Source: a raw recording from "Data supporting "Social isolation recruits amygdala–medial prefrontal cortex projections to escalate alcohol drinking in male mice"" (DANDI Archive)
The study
The authors image neurons in the basolateral amygdala or medial prefrontal cortex of male mice before or during social isolation, to study how isolation and the amygdala-prefrontal pathway relate to alcohol drinking and to neural responses to alcohol and social contact.

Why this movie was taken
It is one of many recordings, not chosen for what it shows and possibly uneventful. Freely moving mouse Cohort13b-M1-1, during isolation, in a 10% sucrose versus water session. Prelimbic cortex, one-photon miniscope through a GRIN lens; GCaMP7f brightens when a neuron is active. Left: background-filtered fluorescence. Right: each pixel minus its 25th percentile in this clip (a difference, not dF/F; brighter means above baseline). The clip runs 0 to 59.7 s, 200 frames, about 0.3 s apart, each averaging 3 raw frames. Cue light at 9.8 s (trial 22 of 30) signals about a minute of access to both bottles. Amygdala axon terminals here are stimulated optogenetically on this trial; light times are not stored. Recorded sucrose licks: 37 from 54.5 to 59.6 s; no water licks. Contrast is fixed; motion and bleaching are uncorrected. Scale not recorded; the picture may be rotated or mirrored.

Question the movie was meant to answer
Does prefrontal activity change around the cue, terminal stimulation or licking, and if so, where and when?

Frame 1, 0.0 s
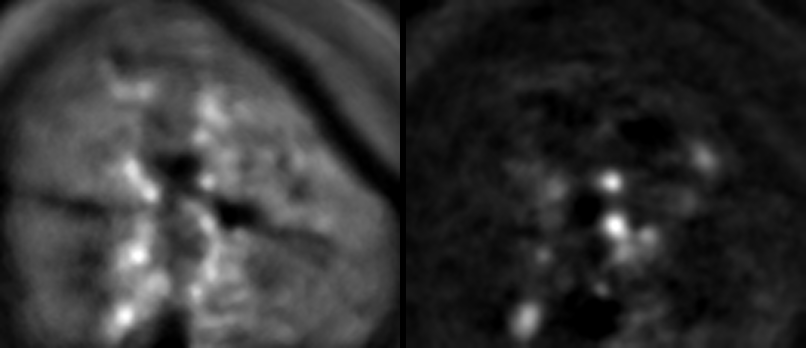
The prelimbic cortex is already active before the cue, with a sparse set of neurons carrying raised calcium while most of their neighbours stay near baseline. Spiking opens voltage-gated calcium channels, and GCaMP7f reports the calcium that enters. Because the indicator decays over a few tenths of a second or more, this glow probably reflects spikes fired just before or during the frame. Two compact, soma-like sources beside the central vessel stand furthest above baseline, with a weaker cluster next to them and a few isolated cells further out. Blood absorbs light, so vessels cross the tissue as dark branches; the bright patches lining them in the filtered image are not all active, since many vanish once baseline is subtracted. One-photon light also blurs depths together, so a spot may combine several cells.

In other work, basolateral amygdala axons release glutamate onto prefrontal pyramidal cells and interneurons, so stimulating them can excite some neurons and, through local inhibition, silence others. This trial will combine that input with a cue at 9.8 s and sucrose licking from 54.5 s. The present activity is therefore spontaneous or tied to unrecorded behaviour, and sets the background against which any response must be judged.

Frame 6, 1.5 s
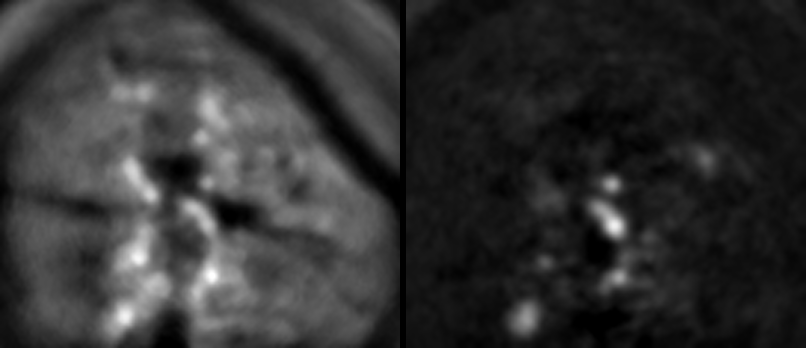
Before the cue, activity shifts between neighbouring sources along the central vessel instead of rising or falling across the whole prelimbic field. The smaller of the two brightest sources fades gradually, as does the weak cluster beside the stronger one. Their neurons have probably slowed or stopped spiking, so calcium is being cleared and GCaMP7f is releasing it. The strongest source stays high, which suggests continued firing, because calcium from a single brief burst would probably have fallen more over 1.5 s.

Meanwhile, a band next to it along the vessel edge brightens from about 0.9 s, and another source further along that edge appears by 0.6 s and persists. These could be newly active cells, and the band could instead be a dendrite. However, the adjacent dark area shifts as the band appears, so slight tissue movement or a change in vessel width could also contribute. The isolated source furthest from the cluster, near the lower edge of the tissue, holds nearly steady, so these changes are local and not shared by every active cell.

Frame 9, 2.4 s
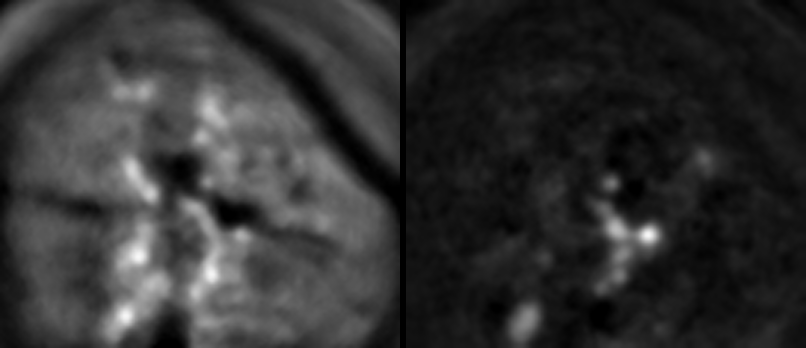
A neuron beside the vessel's side branch fires again, giving the clearest new calcium transient so far. It belonged to the weak cluster next to the strongest source at 0.0 s and had lost more than half of that signal by 1.5 s. It is barely detectable at 1.8 s, distinct at 2.1 s and the brightest source above baseline by 2.4 s. GCaMP7f responds to a brief burst within roughly 0.1 to 0.2 s in other work, so a climb over several frames probably reflects a train of spikes adding calcium faster than it is cleared. A compact spot also emerges in the filtered image while the large vessels barely move, so tissue motion alone is an unlikely cause.

The formerly strongest neuron now declines, so its sustained firing has probably slowed. The adjoining band fades with it as the neighbouring dark area fills in; this could be one cell's soma and dendrite quieting together, but it also strengthens the case for slight movement or vessel change. A weaker stretch further along the vessel edge brightens. All this precedes the cue, so activity can change hands between neighbours without it.

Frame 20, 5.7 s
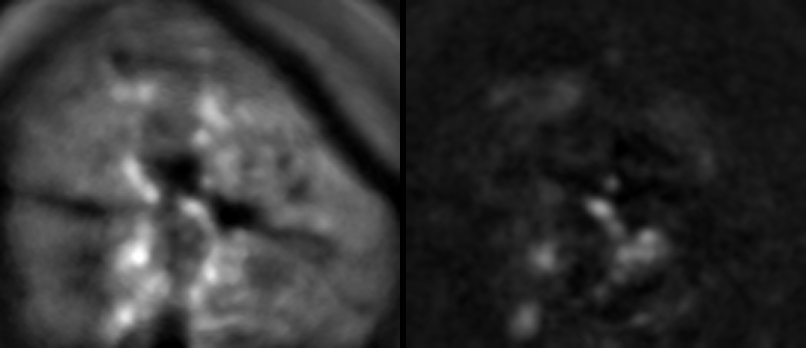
Several prelimbic neurons fire in overlapping sequence, still before the cue. The side-branch neuron stays near its peak until about 3.0 s, then loses roughly half its signal by 5.7 s. GCaMP7f usually falls faster than this after a brief burst in other work, so its spiking probably tapered off, although a large calcium load could also clear slowly. The vessel-junction neuron, the smaller of the two brightest at 0.0 s, had lost more than half its signal by 2.4 s; it now rebounds, peaks near 3.3 s and fades almost to baseline, so it has fired a second burst. The upper end of the vessel-edge band rises next, strongest around 4.2 to 4.5 s, and outlasts the stretch below it. This weakens the idea of a single soma and dendrite quieting together, though changes in the adjoining dark vessel could still contribute.

A softer glow beside the side-branch neuron persists as its core dims, perhaps from neighbouring cells or out-of-focus processes. Near the lower edge a source flares briefly around 3.3 s. By 5.7 s, a source across the central vessel has brightened, and faint, diffuse signal appears in the far upper tissue. The staggered timing argues against one shared drive, but does not show that these cells excite one another.

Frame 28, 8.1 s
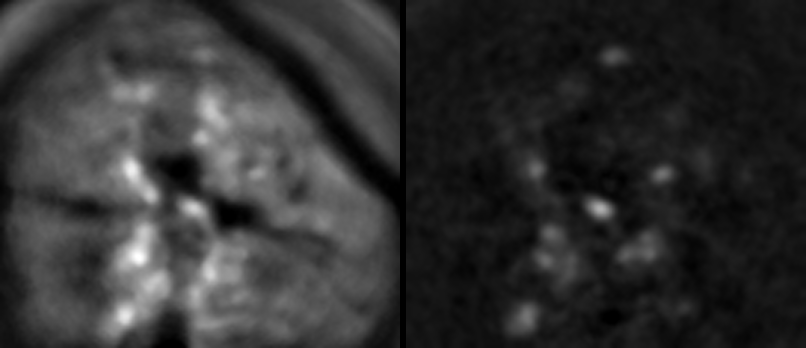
Prelimbic activity becomes more distributed before the cue, as one neuron holds its calcium high while others join at different times and rates. The upper end of the vessel-edge band strengthens until about 7.2 s and stays bright as its tail, which is the neuron that was strongest at 0.0 s, fades to baseline. One rises while the other falls, so they are most likely separate sources and not one cell's soma and dendrite. Continued spiking probably keeps the upper one bright.

A distant upper neuron steps up at 6.0 s and creeps higher until 7.8 s, suggesting a burst followed by further firing. A cell above the side branch appears between 7.5 and 7.8 s and is slightly brighter at 8.1 s, which also fits a burst. The earlier diffuse upper signal fades, as does the vessel-junction neuron.

At 8.1 s, several sources across the central vessel brighten together. This could be shared input, but a single frame of change along a vessel edge could also reflect slight movement. With the cue still 1.7 s away, it cannot be a cue response.

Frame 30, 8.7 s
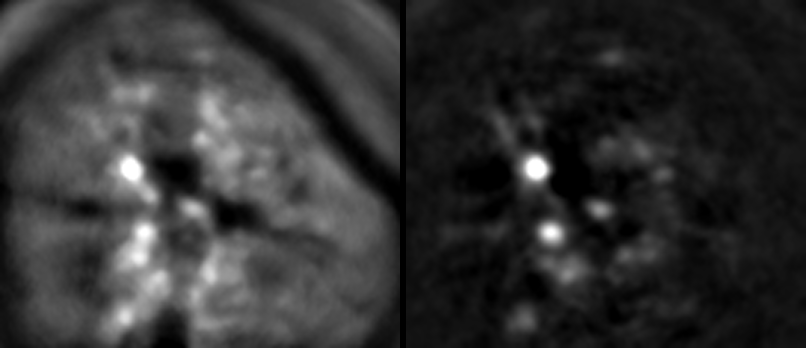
Two neurons across the central vessel fire strongly and nearly together, leading a wider joint rise and producing the largest calcium increases so far. Both were weak at 8.1 s, jump by 8.4 s and brighten further by 8.7 s, so a train or repeated bursts of spikes probably keeps adding calcium. They sharpen into compact somata in the filtered image while the vessels stay in place, so the brightening at 8.1 s now looks more like neural activity than movement. A softer source just below the pair and a group above the side branch climb over the same frames, more slowly.

The matched onsets suggest common input, although one cell could help drive others, independent bursts can coincide, and 0.3 s sampling cannot order their spikes. Not every active cell joins: the vessel-edge soma, the abruptly active cell further out above the side branch and the distant upper neuron fade. The dark flanks could be produced by background filtering around bright cells, so they do not show inhibition. A faint strand beyond the upper neuron may be its dendrite or a vessel border.

The cue is still 1.1 s away and cannot be the cause; terminal stimulation cannot be judged without light times.

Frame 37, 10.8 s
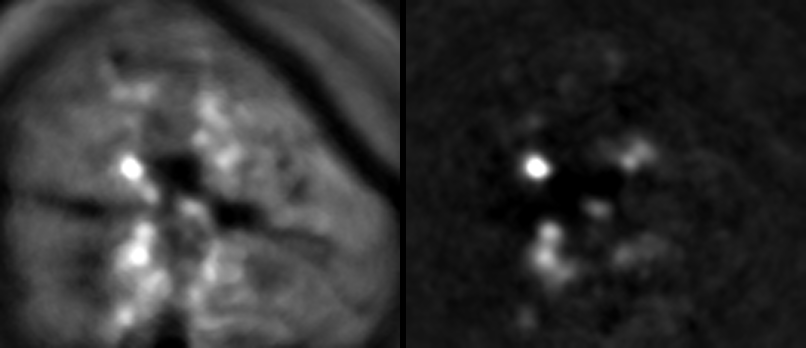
The strongest prelimbic changes around the cue begin before it, so this passage gives no clear cue response. The two neurons that fired together at 8.7 s now part ways. One gains calcium until about 9.3 s and exceeds the display scale, so its steady brightness hides a decline; its saturated core roughly halves in area by 10.5 s. Its partner already dims from 8.7 to 9.3 s. Any shared input therefore probably started both without setting how much each fired.

At 9.6 s the dimmer partner rebounds just as an adjacent soma-like source lights up abruptly, suggesting a second, shared burst. The cue comes at 9.8 s, and sensory delay plus the indicator's rise make it an unlikely trigger even if frame averaging reaches slightly past it. Both fade from 10.2 s. The faint strand beyond the brightest neuron fades too, compatible with a dendrite but not proof.

Above the side branch, the group that began rising near 8.1 s peaks near 9.3 s and subsides. At 10.8 s one of its somata jumps again, nearly tripling in a single frame while its neighbour merely holds. This is about 1 s after the cue, but the group had fired just before it, so a cue or terminal effect remains unproven.

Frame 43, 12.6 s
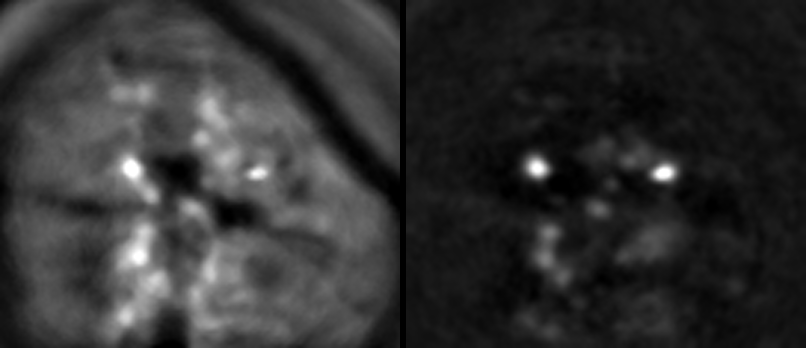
Several prelimbic neurons fire within 3 s after the cue, but one after another. The soma above the side branch that jumped at 10.8 s peaks at 11.1 s and then subsides. Near the lower edge, a soma across the central vessel switches on at 11.1 s, peaks at 11.4 s and falls by half within about a second, as after a brief burst. Then a neuron further out above the side branch begins a strong transient about 2.2 s after the cue. It is faint at 12.0 s, compact by 12.3 s and brighter still at 12.6 s, which suggests a spike train; its elongated core sharpens in the filtered image while the vessels stay put, so movement is unlikely. This cell had flared weakly from 7.5 to 8.7 s, so it also fires without the cue. The spread of onsets does not establish a cue or terminal response; behaviour could also drive it.

The long-active neuron loses roughly a third of its signal, partly hidden because it still exceeds the display scale. The dimmer partner and its neighbour fade together, while a third source at their lower end rises briefly near 12.0 s. Below the side branch, a soft glow spreads gradually outward, probably from out-of-focus cells or neuropil.

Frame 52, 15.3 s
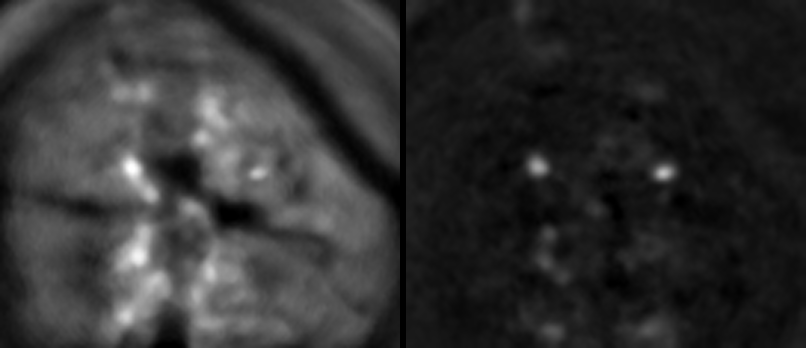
Prelimbic activity mostly winds down about 3 to 5.5 s after the cue, with no field-wide rise to suggest sustained cue-driven firing. The long-active neuron dims steadily, so its spiking is probably tapering, though strong calcium buffering by the indicator could also stretch the decay. The neuron that began firing near 12.3 s behaves differently: it weakens by 13.8 s, partly recovers at 14.1 to 14.4 s, then falls again by 15.3 s. This suggests a second, smaller burst before its calcium clears. The two cells are therefore ending their activity independently.

The dimmer partner and its neighbours keep fading, and the soft glow below the side branch is largely gone by 13.5 s, so it was a passing rise, still probably out-of-focus cells or neuropil.

Near the lower edge of the tissue, the soma that fired at 11.4 s had lost most of its signal by 13.2 s and fires again, peaking at 14.7 s. A source on the other side of the central vessel joins by 15.0 s. Faint upper signals at 15.0 s are too weak to interpret.

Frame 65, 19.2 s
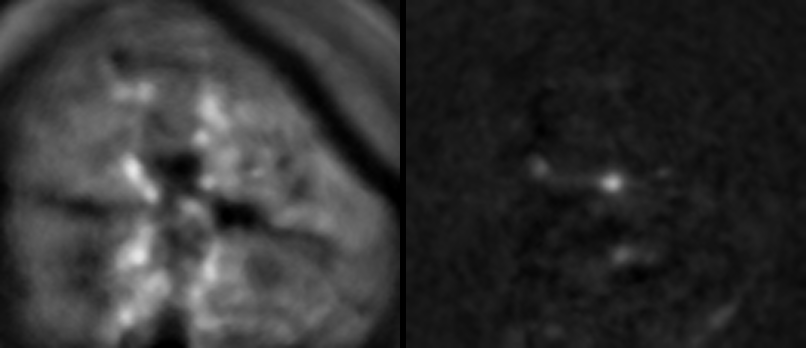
The vessel-junction neuron, just above the side branch and active at 0.0 and 3.3 s, starts another strong calcium transient about 9 s after the cue. It is faint at 18.6 s and by 19.2 s stands furthest above baseline, so a fast burst is likely. A spot also sharpens in the filtered image while the vessels stay put, which favours spiking over movement. The faint strand from it toward the long-active neuron could be a process, but it follows the edge of the dark vessel, so it does not show a connection.

The long-active neuron and the one that began near 12.3 s both dim gradually, halving in about 2 to 3 s; the latter nearly reaches baseline. This is slower than GCaMP7f after brief responses in other work, so firing probably tapered off, although slow clearance of a large calcium load would look similar. The glow below the side branch returns from about 17 s and gains a compact core by 18.0 s, now suggesting a cell among blurred neighbours. Lower-edge sources peak at different times and mostly fade by 19.2 s. This staggered turnover resembles pre-cue activity and gives no evidence of a cue or terminal response.

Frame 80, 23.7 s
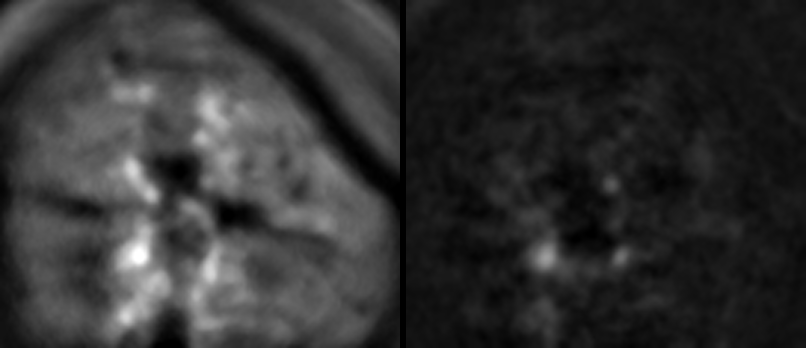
Prelimbic activity passes through a chain of neurons beside the central vessel, each with its own time course, 9 to 14 s after the cue. The vessel-junction neuron dims gradually from 19.2 to 23.7 s, with a small rebound near 22.5 s. Its own transient at 3.3 s fell much faster, so sparse firing probably followed its abrupt start this time. The compact source below the side branch strengthens to about 20.4 s, supporting a single active cell there, then declines slowly and stays raised until about 23.4 s. Between them, the neuron that was brightest at 0.0 s fires again: it is distinct by 20.7 s and mostly gone by 22.2 s, suggesting a shorter spike train. Their overlap could reflect shared input, but their different onsets and durations do not show it.

By 23.7 s, the soma across the central vessel that flared beside the dimmer partner at 9.6 s brightens strongly again, and its spot also intensifies in the filtered image, favouring a new burst. The weaker glow around it could be neuropil, blurred neighbours or slight movement. Meanwhile the long-active neuron has nearly reached baseline. None of this can be tied to the cue or terminal stimulation.

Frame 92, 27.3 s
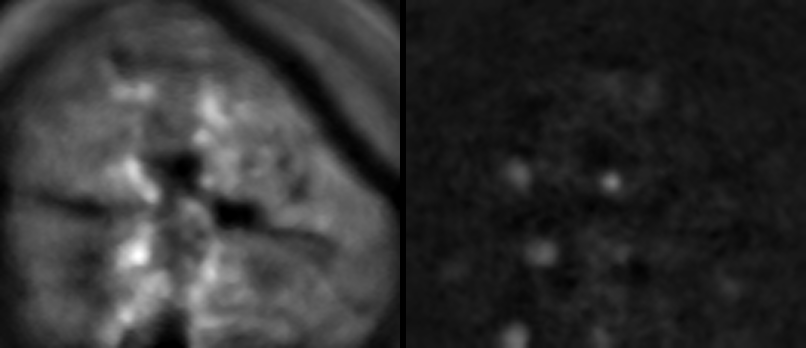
The neuron across the central vessel peaks near 24.0 s and then loses calcium steadily, while other prelimbic cells become active at separate times. Its signal halves in about 2 s and is still above baseline 3 s later. That is no slower than its fall after 9.9 s, so slow clearance of a large calcium load may explain it as well as tapering spikes. The glow around it at 23.7 s is largely gone by 24.9 s while its core stays bright, so much of that glow did not follow this soma; neuropil or slight movement remain possible.

The compact cell below the side branch winds down almost to baseline by 27.3 s. The vessel-junction neuron, nearly silent by 26.4 s, brightens again as a small, sharp soma by 27.0 s, which suggests a new burst. A soma further up across the vessel, only faint earlier, and a lower-edge source are both distinct by 26.7 s and persist. Their similar timing could reflect shared input, but these scattered activations 17 s after the cue resemble the pre-cue turnover and cannot be assigned to cue or terminal stimulation.

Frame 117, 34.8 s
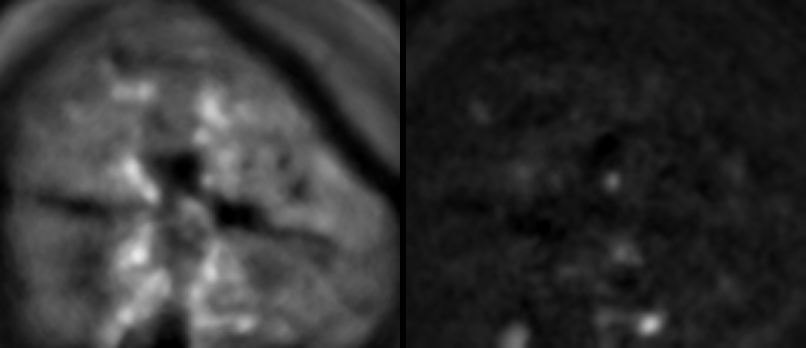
Prelimbic activity falls to a lull near 30 to 31 s, then resumes in a partly different set of neurons, about 20 to 25 s after the cue. The vessel-junction neuron and the soma further up across the vessel both brighten to about 28.5 s and are dimmer by 29.7 s, so shared input remains possible. Both then stay modestly raised, but they separate later: the upper soma has only a small rise near 31.5 s and declines, while the junction neuron surges again near 33.6 s and weakens by 34.8 s. This suggests repeated bursts over sparse firing, since GCaMP7f decay alone cannot produce a second rise.

The neuron that peaked near 24.0 s is almost at baseline by 29.7 s. A soma just above the junction neuron flares briefly at 32.7 to 33.0 s, and signal below the side branch returns more weakly. One lower-edge source goes quiet, then returns from 33.6 s. Across the vessel from it, a soma brightens strongly between 34.2 and 34.8 s and also stands out in the filtered image, favouring a fast burst. The darkening beside the junction neuron at 34.8 s could be slight vessel change, so it does not show inhibition. Sucrose licking is still about 20 s away.

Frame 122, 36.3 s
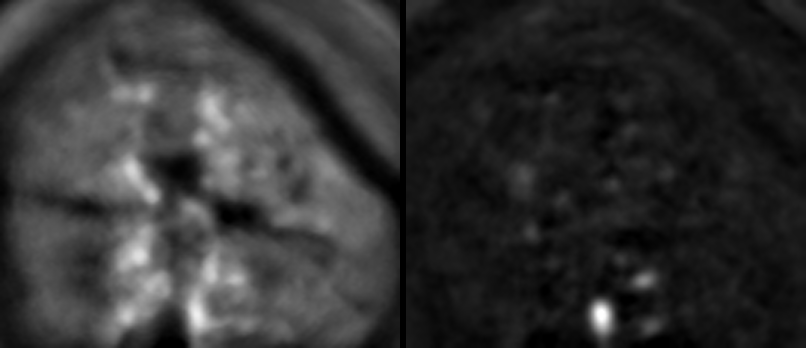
Prelimbic firing moves through three neighbours along the lower central vessel, about 25 to 26.5 s after the cue. As the soma that brightened before 34.8 s loses calcium, a second neuron between it and the side branch appears at 35.1 s, strengthens to about 35.7 s and dims only slightly by 36.3 s. A third, right beside the vessel, is faint at 35.7 s and becomes the brightest source by 36.3 s. Its steep climb over two frames suggests a dense burst or spike train, and the matching compact spot in the filtered image, beside a nearly stationary vessel, favours spiking over movement. The staggered onsets could reflect local excitation or separate inputs; they do not show cell-to-cell transmission.

The vessel-junction neuron, the signal just below the side branch and the lower-edge source across the vessel all fade, so this is turnover, not a field-wide rise. The dark patch beside the junction neuron narrows and largely clears, further supporting slight vessel change or movement over inhibition.

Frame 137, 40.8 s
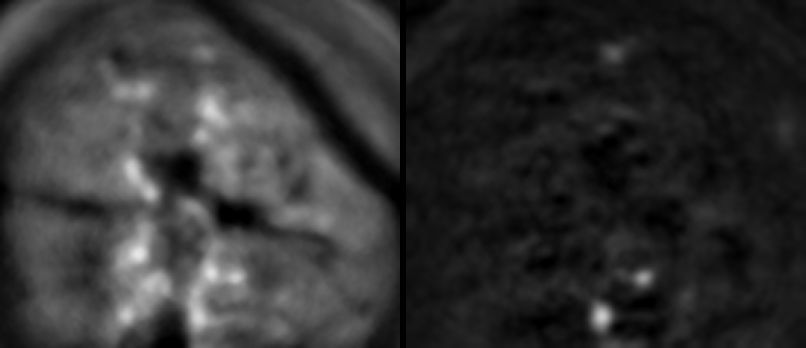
The prelimbic neuron beside the lower central vessel fires hardest early in this interval, then tapers off, while its neighbour stays active. The vessel-side cell exceeds the display scale and probably peaks near 36.9 s; it then loses about half its signal by 40.8 s. That decline is slower than in most cells seen so far, so sparser spiking probably continues, although strong calcium buffering could also stretch it. The neuron between it and the side branch holds nearly level throughout, suggesting sustained firing, while the first of the three fades by about 39 s. Similar starts but different durations again suggest that each cell's own inputs or excitability set how long it fires.

The outer neuron above the side branch flares weakly near 37.5 s and fades. In the far upper tissue, a soma-like source appears by 39.3 s and persists, with a matching spot in the filtered image. It occupies the site of the upper neuron active from 6.0 s, so the same cell has probably fired again. The mottled darkening at 40.8 s could be slight movement and does not show inhibition. About 31 s after the cue, turnover remains local, with no sign of a field-wide response.

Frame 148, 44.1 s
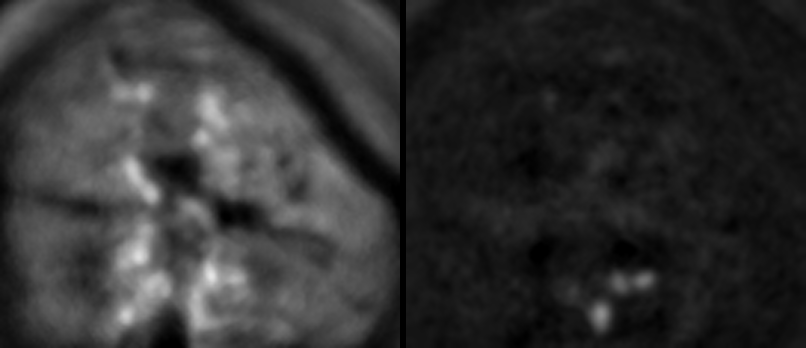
Prelimbic activity narrows to a small cluster beside the lower central vessel, where one source joins as the older ones taper. The vessel-side neuron loses calcium steadily from 40.8 to 44.1 s. GCaMP7f would clear a single burst sooner, so its spiking is probably thinning out rather than stopping. The sustained neuron nearer the side branch also dims, but only slightly, so it probably keeps firing.

Right next to that neuron, on its vessel side, a faint source becomes distinct at 42.6 s, weakens by 43.5 s and strengthens again by 44.1 s, suggesting two small bursts. Its neighbours do not fluctuate in step, which argues against whole-field movement, but it borders a permanently bright patch, so a slight local shift could contribute.

The far upper source fades almost to baseline. The mottled darkening at 40.8 s is largely gone by 42.0 s, as expected of brief movement. Some 34 s after the cue, this remains local turnover.

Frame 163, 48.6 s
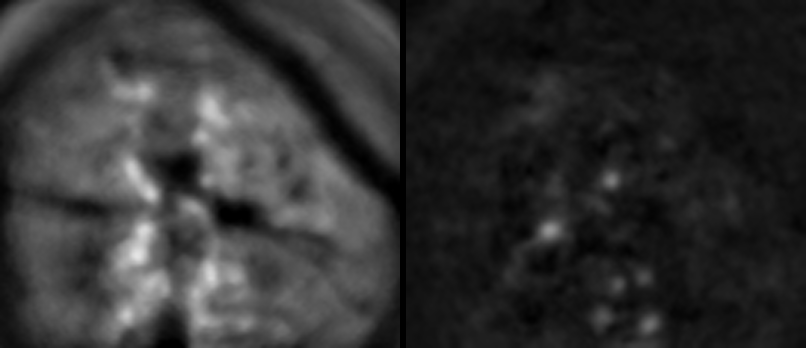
Prelimbic activity spreads from the lower cluster back to the vessel junction, where the junction neuron fires in repeated bursts. It is at baseline at 44.1 s, peaks at 44.7 s, dims to almost half by 45.9 s, then climbs again to a second peak at 46.5 s before declining. Decay alone cannot produce that second rise.

The small source beside the sustained neuron flares at 46.2 s and has fallen sharply by 47.1 s, suggesting a short, dense burst. Its core brightens in the filtered image while the vessels stay put, so the earlier worry about a local shift weakens. Its two older neighbours keep fading, and another lower-edge source emerges from 47.1 s and strengthens.

Across the central vessel, a soma-like source appears by 48.6 s at the site of the dimmer partner active from 8.4 s, so that cell has probably fired again. However, streaky changes from 47.7 s suggest brief movement, so the curved strand beside it is not reliable evidence of a dendrite. Licking is still about 6 s away, and these separate time courses show no common response.

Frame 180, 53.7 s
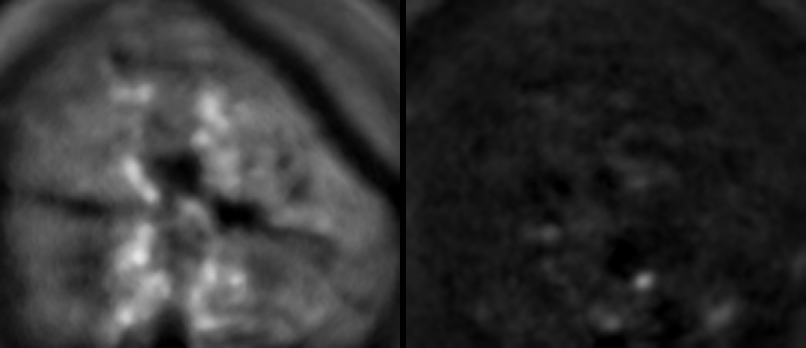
Prelimbic activity moves through a row of neurons above the side branch, then returns to the lower cluster shortly before licking. As the junction neuron dims, its outer neighbour is suddenly bright at 49.5 s. A third source further out, the outer neuron that fired strongly near 12.6 s, rises from 51.0 s and peaks near 51.6 s; both outer cells are weak by 53.7 s. They glow side by side, so these are separate sources rather than one displaced cell; shared input or local excitation could stagger them.

The soma across the central vessel stays bright at 49.5 s after its strand has gone, then fades. That supports a real burst and a movement artefact for the strand.

Near the lower edge, a source flares by 51.0 s and loses only about half its signal by 53.7 s. The sustained neuron, dim at 51.0 s, surges by 51.9 s and stays high, suggesting renewed firing. Its rise precedes the first lick by over 2 s, so tasting cannot cause it; approach could, but similar surges occurred throughout. The dark patch beside it may be slight movement or filtering, not inhibition.

